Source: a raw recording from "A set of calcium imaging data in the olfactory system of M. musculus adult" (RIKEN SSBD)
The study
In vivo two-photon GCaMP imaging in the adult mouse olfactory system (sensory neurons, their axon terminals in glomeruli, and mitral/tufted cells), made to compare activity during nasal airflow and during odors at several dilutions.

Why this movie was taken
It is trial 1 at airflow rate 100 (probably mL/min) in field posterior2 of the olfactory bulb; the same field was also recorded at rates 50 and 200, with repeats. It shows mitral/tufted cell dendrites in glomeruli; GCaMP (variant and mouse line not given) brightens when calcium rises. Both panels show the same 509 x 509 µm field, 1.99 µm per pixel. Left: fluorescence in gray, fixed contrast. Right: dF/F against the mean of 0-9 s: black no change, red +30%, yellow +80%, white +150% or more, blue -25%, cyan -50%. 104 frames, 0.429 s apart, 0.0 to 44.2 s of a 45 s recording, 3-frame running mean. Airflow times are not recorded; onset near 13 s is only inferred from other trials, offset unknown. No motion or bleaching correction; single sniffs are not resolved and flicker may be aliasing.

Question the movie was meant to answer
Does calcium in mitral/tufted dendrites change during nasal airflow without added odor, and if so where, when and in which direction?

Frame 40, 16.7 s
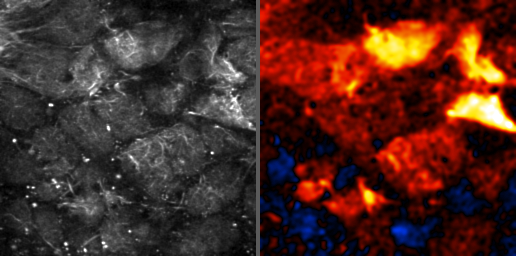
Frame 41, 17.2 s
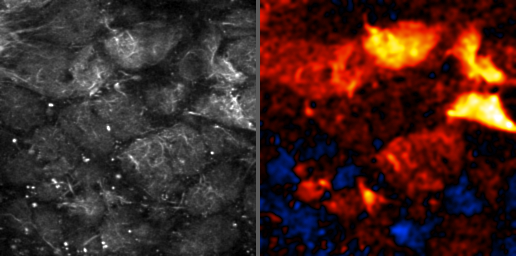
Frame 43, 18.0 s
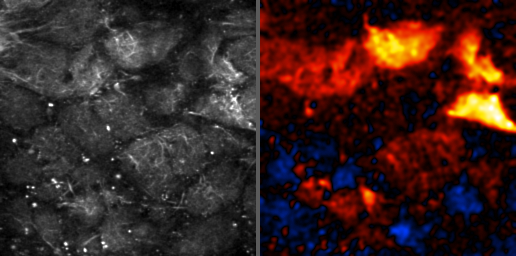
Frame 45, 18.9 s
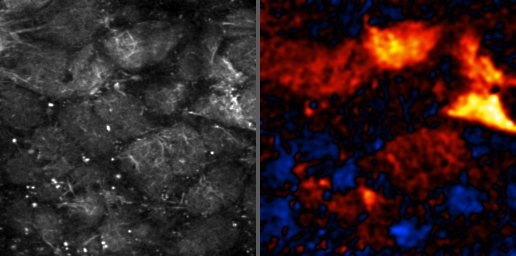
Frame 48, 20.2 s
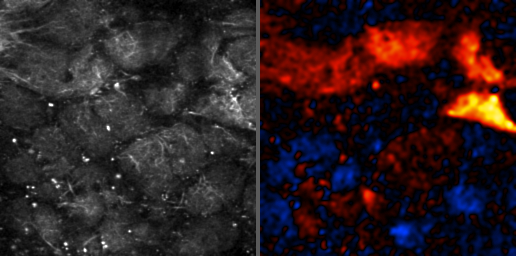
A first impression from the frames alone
The after-response map looks like the negative of the sustained-response map. Frames: regions weakly or clearly below baseline during 16.7-23.6 s are largely the same ones that become raised at 24.9-32.6 s, while the strong sustained tufts settle at or slightly below baseline. The match is not complete: the lower-right glomerulus stays low until about 29 s. Inference: this could be post-inhibitory rebound, restored ongoing sensory input, or a receptor class that prefers falling flow. A spatial sign reversal at stimulus end would give the bulb a contrast signal for offset.

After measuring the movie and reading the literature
Same glomeruli light up when nasal airflow stops
After the presumed end of nasal airflow, the same nine smell-map units brightened in nearly every one of six recordings of one mouse field, but this pattern was only a partial negative of the activity during the flow, and not at the lowest flow rate.

The bold part of the original reading, a spatial sign reversal at stimulus end, fails its own test in the one rate-50 movie, where the sustained-after relation is positive. At rate 100 it disappears once a smooth spatial trend is removed. The causal tests, sensory-axon or glutamate imaging with a flow trace, could not be run.

What is seen is narrower and solid. After the presumed end of flow, near 23.5 s, nine glomeruli in this field brighten: they rise in 54 of 54 glomerulus-by-movie cases and exceed resting level by 5% in 53. I chose those nine with the maps in view, but unselected tiles agree: 71 to 77 of the 100 strongest are shared with each of five other movies, against about 10 by chance. The three-frame mean and excerpted stills could not create this, and lateral movement is small; depth movement was not measured.

The negative match with the steady map is partial. In trial 1, 5 of 7 suppressed segments later rise, 8 of 57 near-baseline ones do, and 1 of 28 sustained ones does. The relation is negative in five of six movies, four of them beyond shuffles.

The burst at flow onset is a better predictor. Glomeruli with small onset bursts tend to brighten at the end: segment rho is -0.43 to -0.63 in six of six movies, and the tile relation survives removal of position and resting brightness. It is not a rule. About half or more of weak-onset segments never brighten, and two OFF glomeruli have sizeable bursts. At rate 50 the after-map has begun to appear before the presumed end.

On cause, rebound predicts more brightening after deeper suppression. In seven of nine OFF glomeruli the trend across movies is the other way, though with six points each and four from one rate. Three OFF glomeruli lack clear suppression, and the lower-right one is suppressed without overshoot. The late tuft cuts both ways: suppressed early in six of six movies, which allows rebound, yet its later steady level falls from rate 50 to 200. I infer, without a test, that some inputs prefer low flow or sense odor that strong flow removes. Release from inhibition remains open.

OFF responses and rebound are known for odors in mouse glomeruli and juxtaglomerular cells (PMC3578271). What is left as new is a recurring airflow OFF map in mitral/tufted glomeruli, in one field. The source paper could not be found or read and may plot it.

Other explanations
1. Post-inhibitory rebound as main cause (about 15-20%). For: 5 of 7 suppressed segments rise in trial 1; the late tuft was suppressed early in 6 of 6. Against: within-glomerulus correlation of steady level with after-response is positive in 7 of 9 OFF glomeruli (OFF_C +0.97, late tuft +0.93) and only weakly negative in 2 (-0.25, -0.43); three OFF glomeruli lack clear suppression; the lower-right one is suppressed without overshoot, as is OFF_E at rate 200. Each correlation has six points, four from one rate, so this is weak evidence.
2. Release from lateral or feedforward inhibition (about 25%). For: half-rises fall about -0.5 to +3 s from the half-fall of the right-edge sustained tuft. Against: nearly the same map at rate 50, where few tufts were sustained. At 0.43 s per frame with a 3-frame mean, order cannot separate it from sensory change.
3. Simple return of ongoing activity (about 10%). Against: signal exceeds 2 baseline SD in 50 of 54 cases. For: the 4 that do not are in OFF_A and OFF_E, and OFF_A fluctuates before onset.
4. Artefact of motion, drift, bleaching or baseline (below 5%). Against: glomerulus-shaped, repeats in six movies. Depth movement was not measured.
5. Full sign reversal used as an offset-contrast code (below 10%). Fails at rate 50; no test of coding was possible.

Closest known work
Nearest: PMC3578271 (passages opened). Mouse bulb two-photon: OFF responses in 3% of responding juxtaglomerular cells and 2% of responding glomerular regions, 11% of glomerular regions inhibited, rebound spiking in 4 of 7 odor-inhibited neurons. Same: OFF and rebound at glomerular level. Differs: odor, mainly juxtaglomerular cells. Left as new: a repeated OFF map of mitral/tufted glomeruli for airflow without added odor, similar at three rates, in one field.
PMC8059884 (passages opened): suppressed mitral/tufted calcium nearly always came with suppressed glutamate; odor, not airflow end.
PMC8691435 (passages opened): clean air excites and inhibits bee glomeruli, excitation scaling with flow; OFF map not found in passages read.
PMC3027679 (passages opened): rat mitral/tufted units and field potentials at several nasal flow rates with deodorized air; glomerular OFF map not found in passages read.
PMC8127944 (passages opened): leaves out plume onset and offset.

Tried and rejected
COULD PROCESSING MAKE IT? The 3-frame running mean blurs timing by about 0.4 s but cannot make a signal lasting 6 s or more. The stills were excerpts; I used all 104 frames. The projection is fixed-contrast gray with gamma 0.8, which I inverted; bright onset pixels may be compressed, so onset ranks are safer than sizes. Unnormalised dF keeps the signs, so division by baseline is not the cause. Blur and out-of-focus light could spread signal between neighbours; not corrected.
MOTION: trial 1 shift 0.3-0.5 px between windows, registered afterwards; depth not testable.
BASELINE: halves, 9-12.8 s and late references tried; late weakens the sustained-after relation.
SPATIAL TREND: removes sustained-after at rate 100, not onset-after.
DEPTH-DEPENDENT REBOUND: not supported.
CORRECTION to my first submission: the positive within-glomerulus correlations are 7 of 9, not 6 of 9, and OFF half-rise lags reach 3 s, not 2 s.
LIMITS: OFF ROIs were drawn with the after-maps in view, so the 53 of 54 count is selected; tile overlaps are not. Segments used movies other than trial 1, so only trial 1 is independent of them. The first segmentation call failed and was repeated.

